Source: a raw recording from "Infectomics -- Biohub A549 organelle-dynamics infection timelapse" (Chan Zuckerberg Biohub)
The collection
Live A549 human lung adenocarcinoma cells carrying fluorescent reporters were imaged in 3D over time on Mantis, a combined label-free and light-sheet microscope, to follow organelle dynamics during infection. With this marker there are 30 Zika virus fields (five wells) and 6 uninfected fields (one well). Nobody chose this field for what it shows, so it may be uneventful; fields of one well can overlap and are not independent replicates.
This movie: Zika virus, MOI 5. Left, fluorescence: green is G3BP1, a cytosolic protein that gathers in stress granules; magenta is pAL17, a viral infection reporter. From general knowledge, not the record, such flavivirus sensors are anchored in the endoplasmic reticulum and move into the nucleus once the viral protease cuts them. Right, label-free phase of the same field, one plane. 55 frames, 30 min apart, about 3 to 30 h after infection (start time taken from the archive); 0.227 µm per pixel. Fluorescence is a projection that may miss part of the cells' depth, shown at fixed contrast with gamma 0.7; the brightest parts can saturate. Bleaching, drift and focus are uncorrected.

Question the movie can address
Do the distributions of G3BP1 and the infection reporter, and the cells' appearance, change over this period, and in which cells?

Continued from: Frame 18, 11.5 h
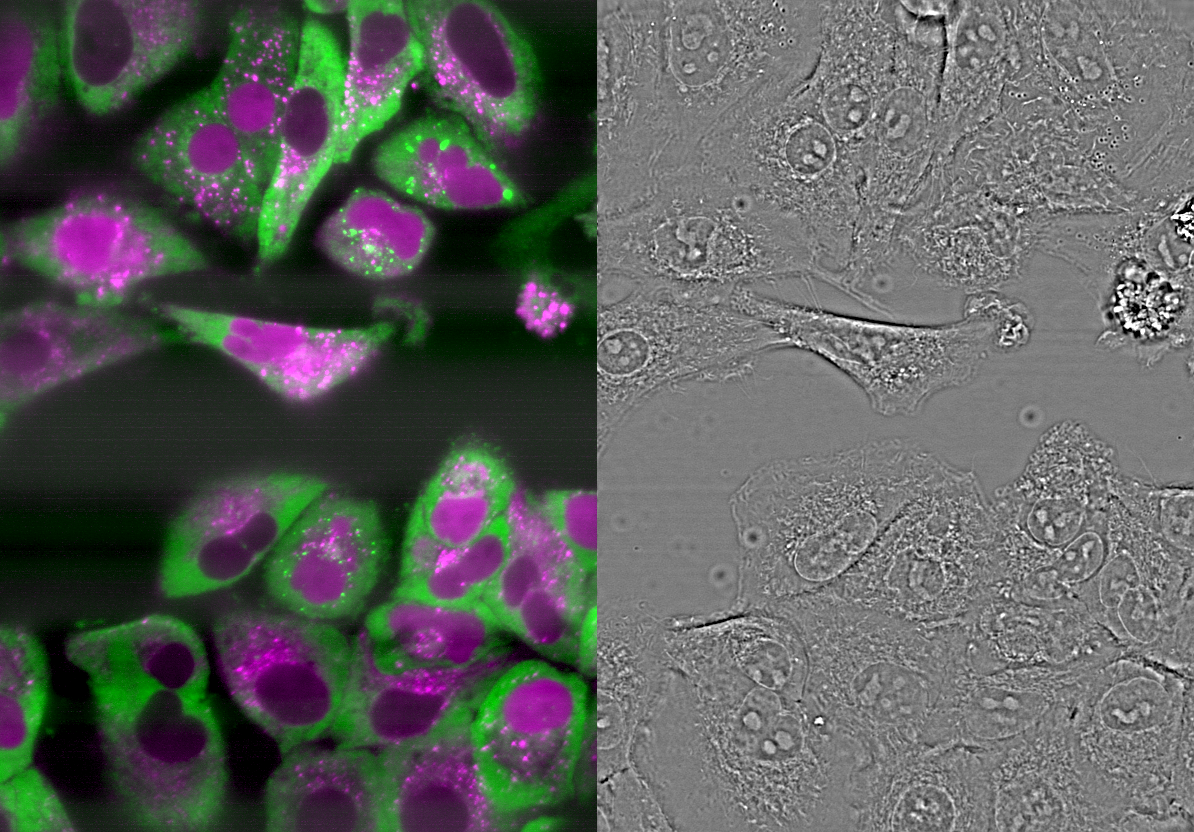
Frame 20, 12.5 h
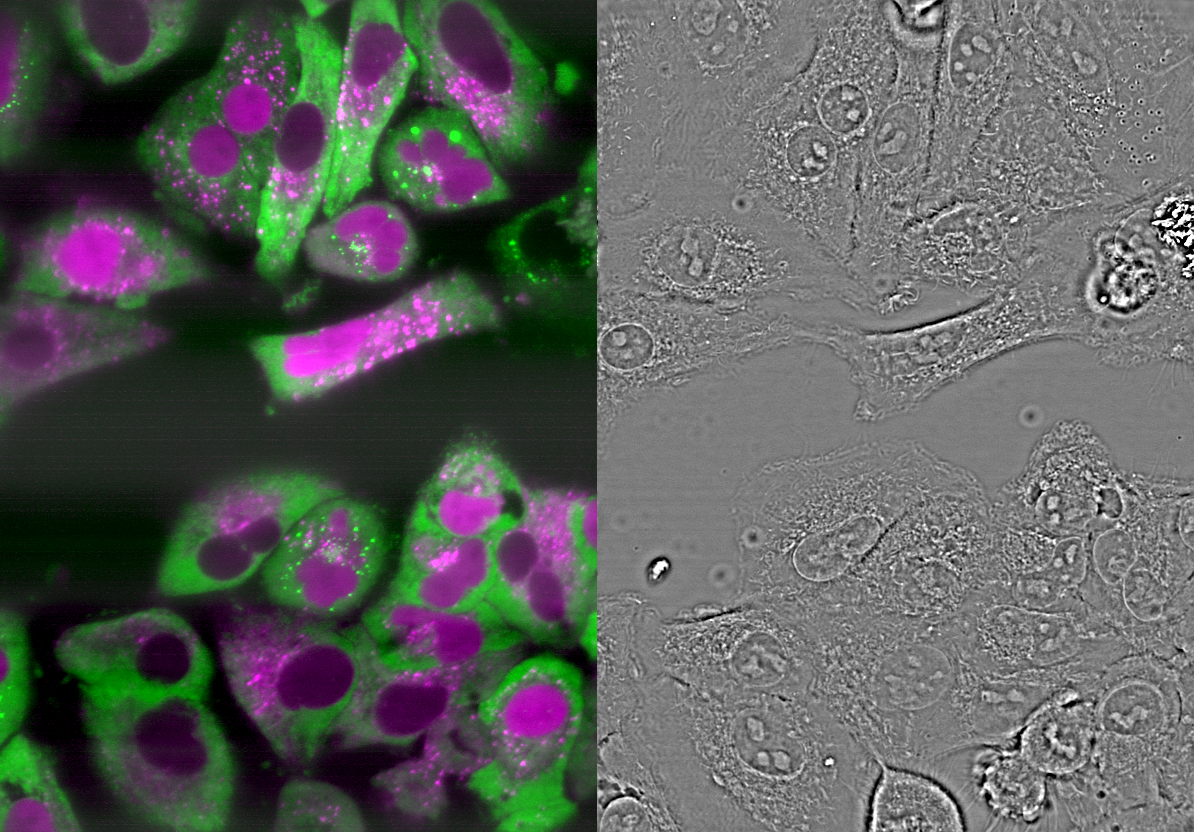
Sensor cleavage is now probable in several cells, because pAL17 goes on rising in nuclei long after, or wholly without, division. The undivided lower-edge nucleus has tripled its pAL17 since 6.0 h, and the upper binucleate cell's two nuclei have also brightened. The gap cell's spreading daughter is brightest: its nuclear pAL17 rises by 12.0 h and stays high at 12.5 h, hours after its probable division. There the cell also drops its tail and narrows into a block, so a thicker nucleus or overlying ER could contribute.

G3BP1 foci persist in both upper sisters, merging or sorting into fewer, larger bodies in one, and in the lower-colony cell. A further cell, beside the dying one, gains foci by 12.0 h. Its nucleus is dark for pAL17, but the whole cell carries almost none of the reporter, so it cannot show whether cleavage has occurred.

The dying cell loses its pAL17 clumps while its swollen body remains in phase, through rupture or lifting from the imaged depth. In the lower colony, one cell loses its nuclear outline at 12.0 h, then two blebbing bodies lie there, probably late division. A neighbour rounds up.

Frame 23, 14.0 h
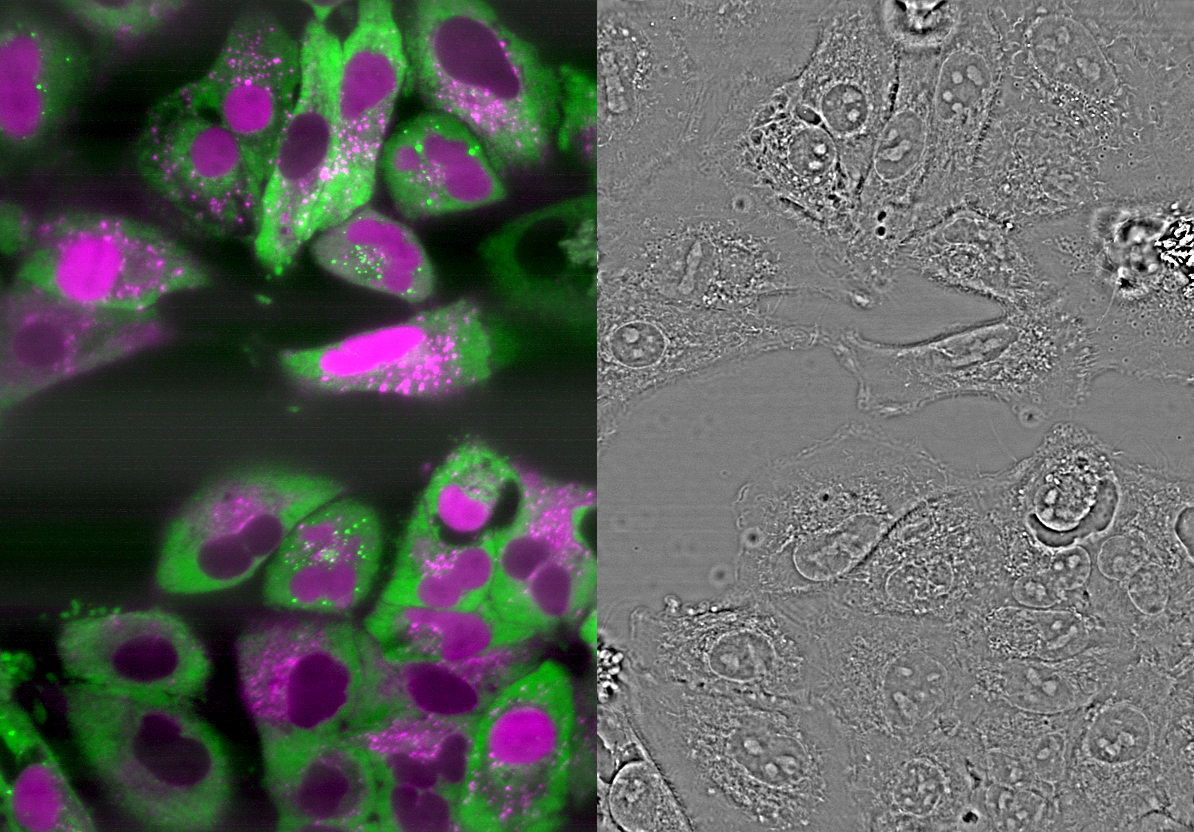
Sensor cleavage is now the better explanation for a growing minority of cells. In the gap cell's spreading daughter the nucleus becomes a smooth, sharply bounded, pAL17-filled oval by 13.5-14.0 h while the cell widens again, which argues against thickness alone. The undivided lower-edge nucleus continues to fill, and a G3BP1-rich upper cell, also undivided, has roughly doubled or more its nuclear pAL17 since 11.0 h. The newly divided lower cells weaken mitotic retention as an alternative: they respread with comparatively dark nuclei, confirming late division. The compact sister of the gap cell also keeps a bright nucleus. Together they fit an active viral protease, though the brightest nuclei may be saturated and pAL17 puncta remain.

G3BP1 stress foci are reversible in one cell: beside the dying body, they vanish by 13.0 h, leaving diffuse G3BP1, so translation there has probably resumed. Foci persist in both upper sisters and the lower-colony cell.

At the lower gap edge, a vacuole excluding both reporters grows into a crescent against a rounded, pAL17-rich nucleus. It could be swollen endosomal membrane or one cell enclosing another; infection as its cause is unproven. The upper binucleate cell becomes rougher in phase, probably contracting.

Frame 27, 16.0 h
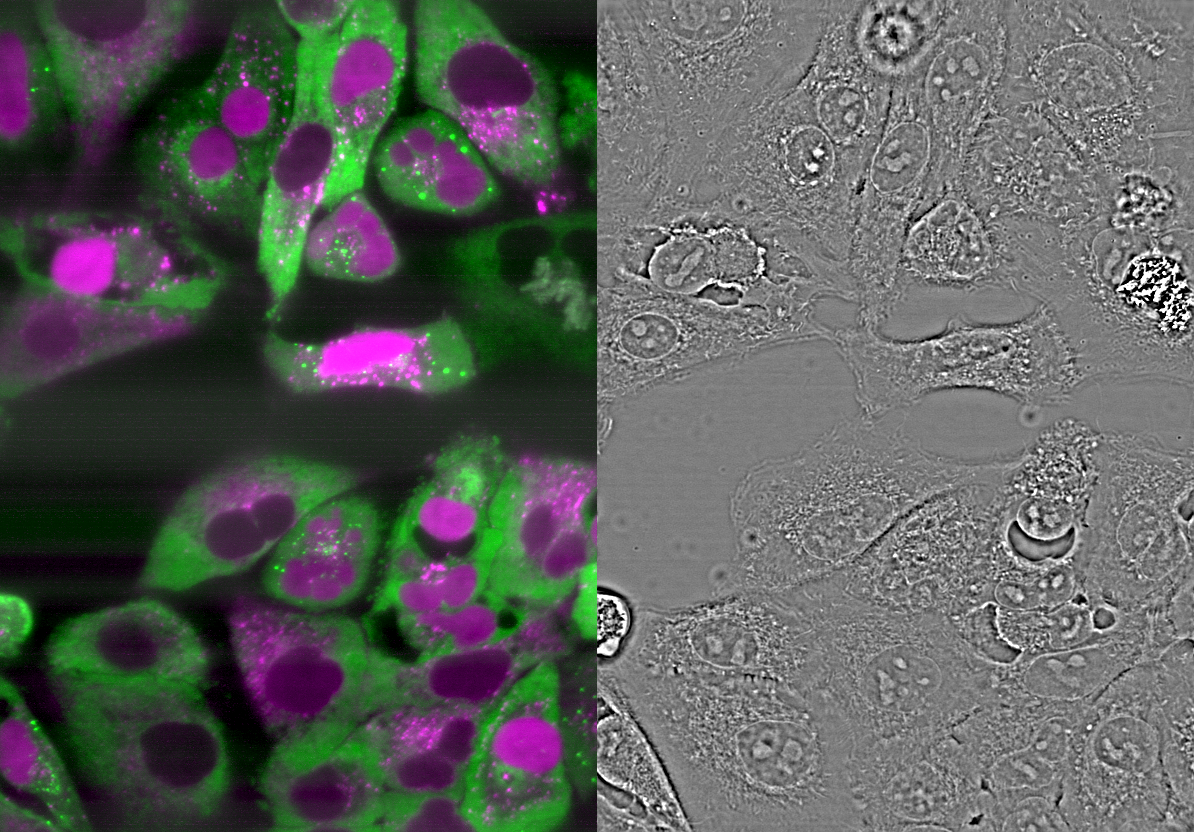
The gap cell's spreading daughter now combines probable sensor cleavage with a stress response. Its nucleus stays filled with pAL17, though saturated, while small G3BP1 foci appear by 14.5 h and become fewer and larger by 16.0 h. They probably fuse and grow as translation stalls. This cell acquired its nuclear signal hours before its foci. Viral RNA sensed through PKR would fit, but is not shown.

Vacuolation is spreading as well. In the upper colony, the gap cell's other probable daughter, its nucleus also filled with pAL17, swells internally from 15.0 h. By 16.0 h large spaces excluding G3BP1 surround the nucleus and an adjoining granular zone rimmed by pAL17 puncta. The lower crescent persists; beside the same nucleus a compact G3BP1-rich patch brightens by 16.0 h, and new spaces open around neighbouring nuclei. In other work Zika causes ER-derived vacuolation, though separation between cells or engulfment could explain some of these. Several neighbours keep pAL17-dark nuclei and diffuse G3BP1, so responses remain cell-specific.

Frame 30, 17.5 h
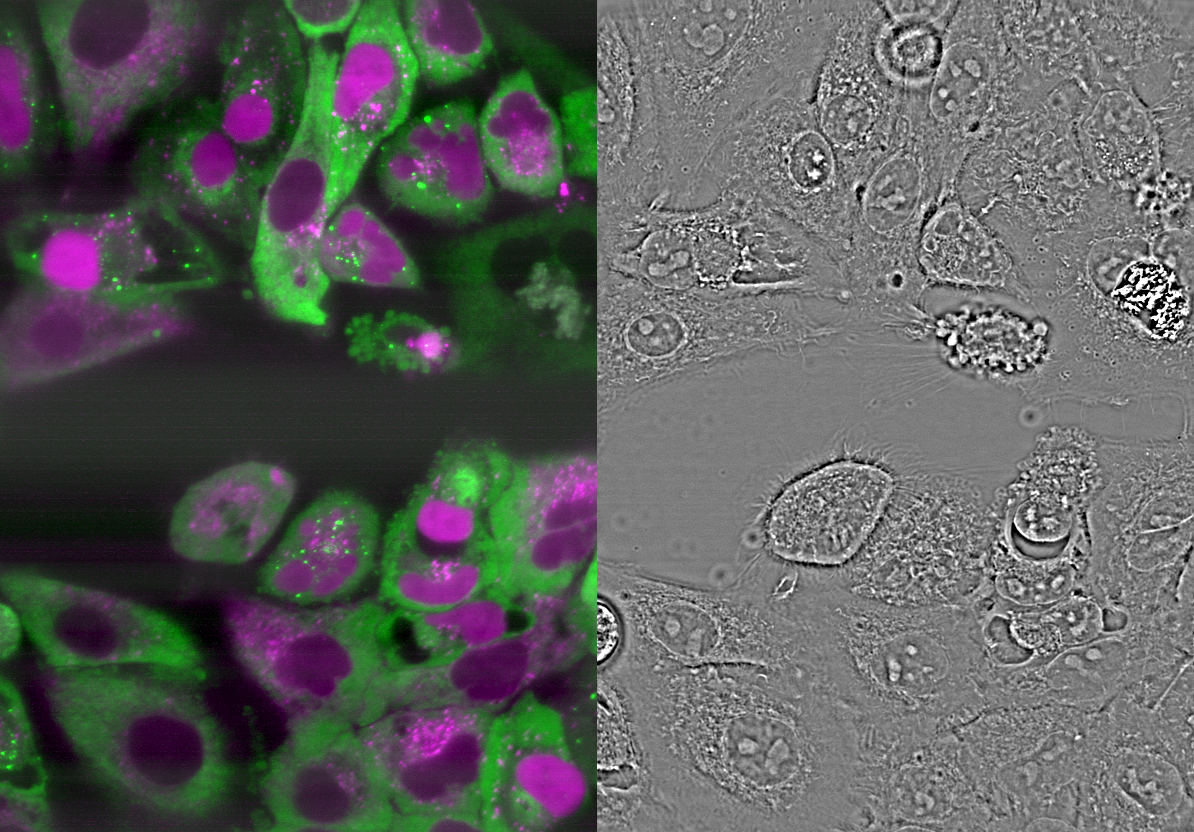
The gap cell's spreading daughter collapses, probably by apoptosis. After sensor nuclear signal from about 12 h and G3BP1 foci from 14.5 h, its nucleus becomes indented by 17.0 h. Within the next half hour the body shrinks into blebs on retraction fibres and loses most of its nuclear pAL17, leaving one clump. Nuclear breakdown, leakage or leaving the imaged depth could explain that loss. The sequence fits infection, then stress, then death, but one cell cannot show cause.

The vacuolated upper cell, whose nucleus was already filled with pAL17, now develops G3BP1 foci in its remaining cytoplasm by 17.0-17.5 h, a second cell in which nuclear sensor precedes foci.

Cells with pAL17-dark nuclei still divide. One at the upper edge loses its nuclear boundary at 16.5 h and is two round daughters by 17.0 h, which respread with lobed nuclei. The lower binucleate cell rounds by 17.5 h, its nuclear boundaries gone, probably entering mitosis.

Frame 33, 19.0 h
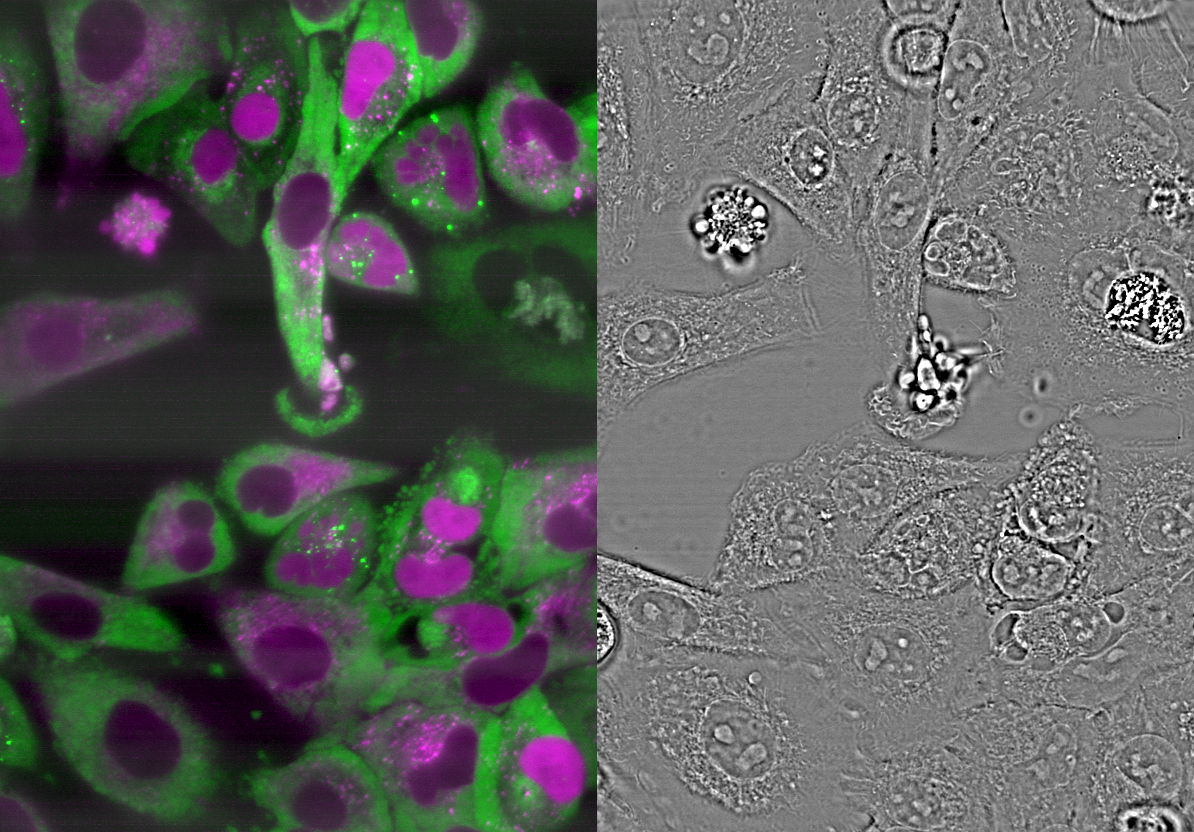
The gap cell's second probable daughter now follows its sister through sensor nuclear signal, stress foci, then death. This vacuolated upper cell, its nucleus already filled with pAL17, collapses within half an hour into a blebbing body at 18.0 h, then a compact refractile remnant without a recognisable nucleus. The repeat supports a link between infection and death, probably apoptosis, but sisters are not independent cases. In A549 cells carrying a similar sensor, more than half died within 16 h of nuclear signal (PMC5850402).

The gap cell's corpse rounds, touches the tip of the elongated G3BP1-rich cell by 18.5 h, and is in pieces at 19.0 h, partly encircled by a G3BP1-containing lobe. That cell may be starting to engulf it, as epithelial cells can; ordinary ruffling is possible, and internalisation is not shown.

The lower binucleate cell finishes dividing. Its daughters respread by 18.0 h with lobed, pAL17-dark nuclei and sensor gathered alongside, again showing that mitosis alone need not leave bright nuclei.

The lower crescent vacuole shrinks and is nearly gone by 19.0 h, so this space was reversible, while probable blebs line the cell's edge. A perinuclear G3BP1 patch persists there, and a second strengthens in a filled neighbour.

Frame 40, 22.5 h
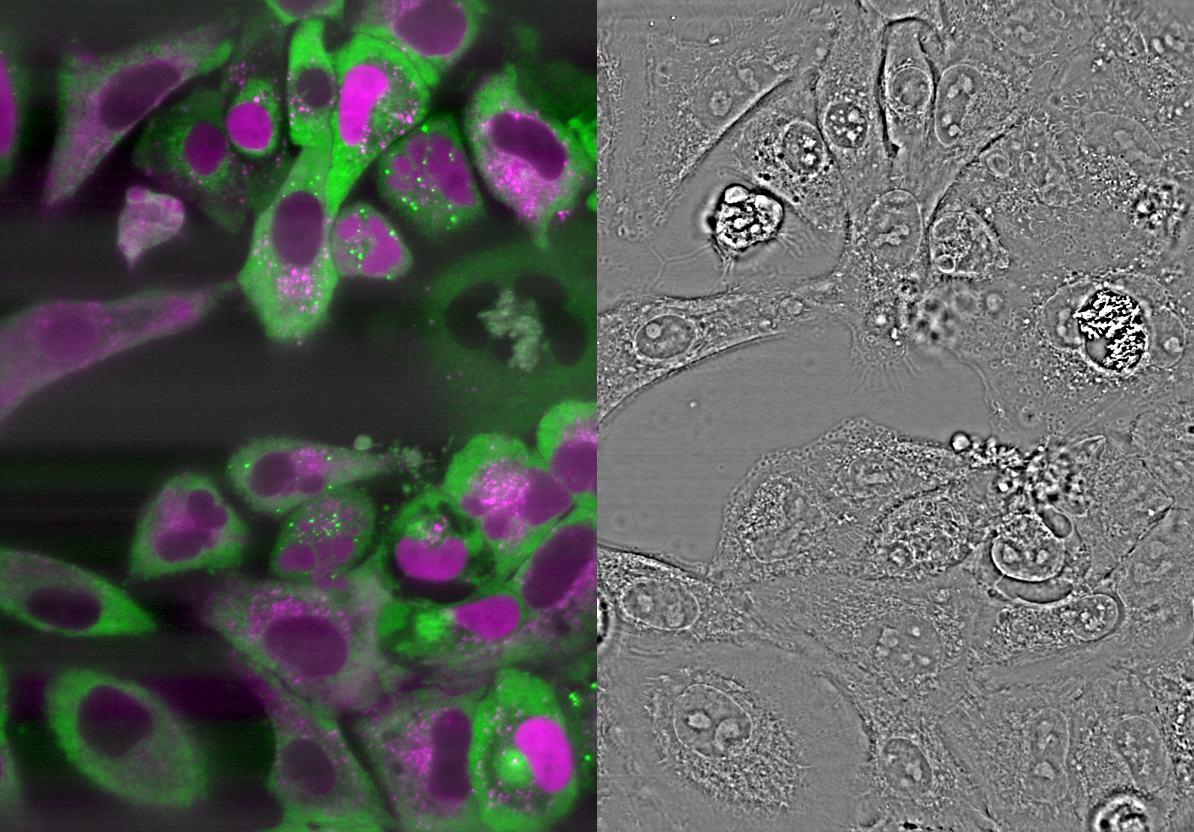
A third cell with a pAL17-filled nucleus dies. At the lower gap edge it is intact at 20.0 h, has lost its bright nucleus by 21.0 h and is scattered debris by 22.0 h. Its partner survives, its nucleus still filled, ringed by spaces excluding G3BP1, either swollen membrane or gaps left by the dead neighbour.

Three cells with such nuclei, including this one before death, hold a compact G3BP1-rich patch beside the nucleus, most striking near the lower edge at 22.5 h. Zika replication compartments form there, and G3BP1 is reported to bind viral RNA, but thicker cytoplasm squeezed by swollen membranes would look similar.

An adjacent cell divides, rounded at 20.0 h and respreading with lobed nuclei by 21.0 h. A tapered cell whose nucleus stays pAL17-dim gains small G3BP1 foci, so stress need not follow detectable cleavage.

The elongated cell's lobe swings away from the corpse, making my engulfment suggestion weaker; ruffling is likelier, and its own pAL17 puncta are of uncertain origin.

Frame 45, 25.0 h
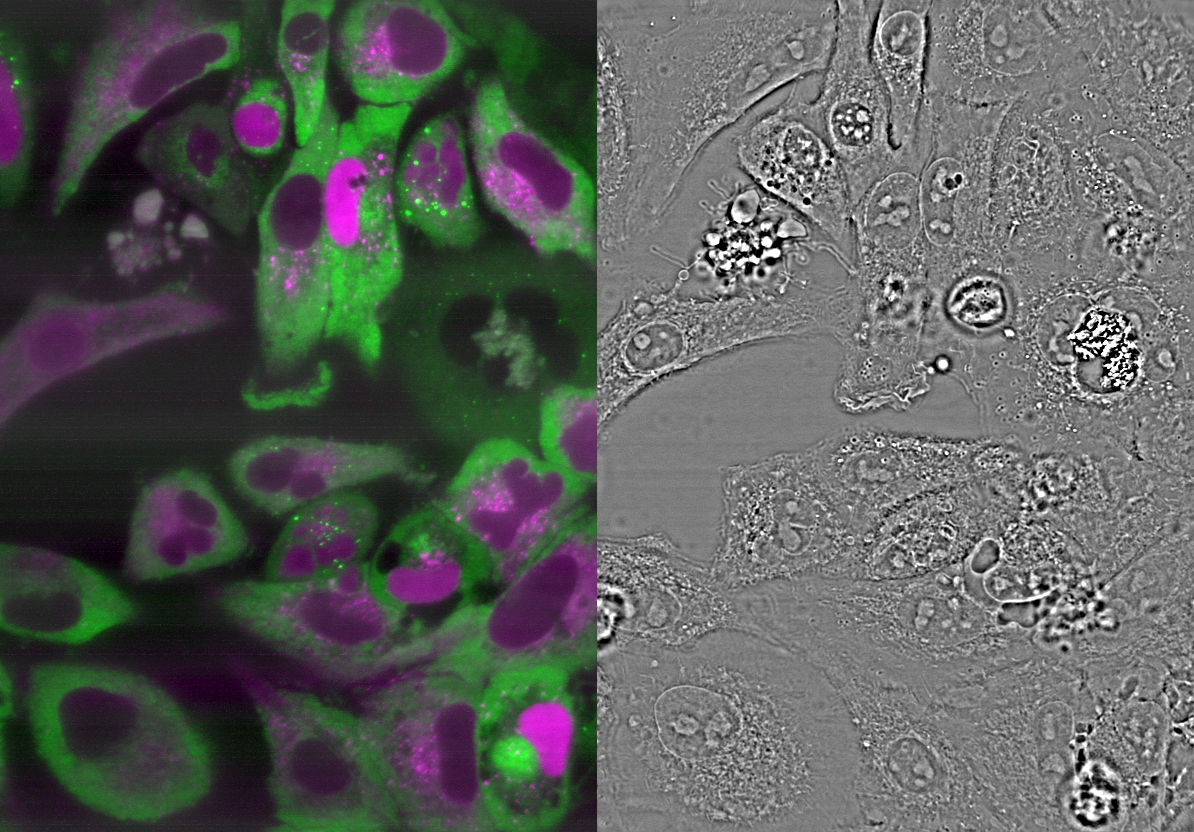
Two more cells die by 23.5 h, probably by apoptosis. In the upper colony, the stressed sister nearer the gap, which had kept its G3BP1 foci since 11.0 h, goes from intact to blebbing within half an hour, leaving a refractile corpse. Its lobed nucleus had long held pAL17 well above that of dark neighbours, though below the brightest, so infection is probable. Its sister keeps its foci and survives, so the response is not immediately lethal. In the lower colony, a cell with a pAL17-filled nucleus and G3BP1-rich patch shrinks and dims by 23.0 h, then fragments.

The similar cell at the lower edge survives. Its patch grows into a compact ball set in a concavity of the nucleus, fitting an expanding perinuclear replication compartment better than randomly squeezed cytoplasm, though unproven.

The pale cell whose foci vanished at 13.0 h regains small scattered foci from about 23.0 h, a second, milder stress episode. Nuclear sensor does not stop movement: one filled cell, its G3BP1 diffuse, advances past the dead cell's site, its nucleus locally indented or overlain by 25.0 h. The elongated neighbour ruffles, retracts and ruffles again, supporting ordinary exploration over engulfment.

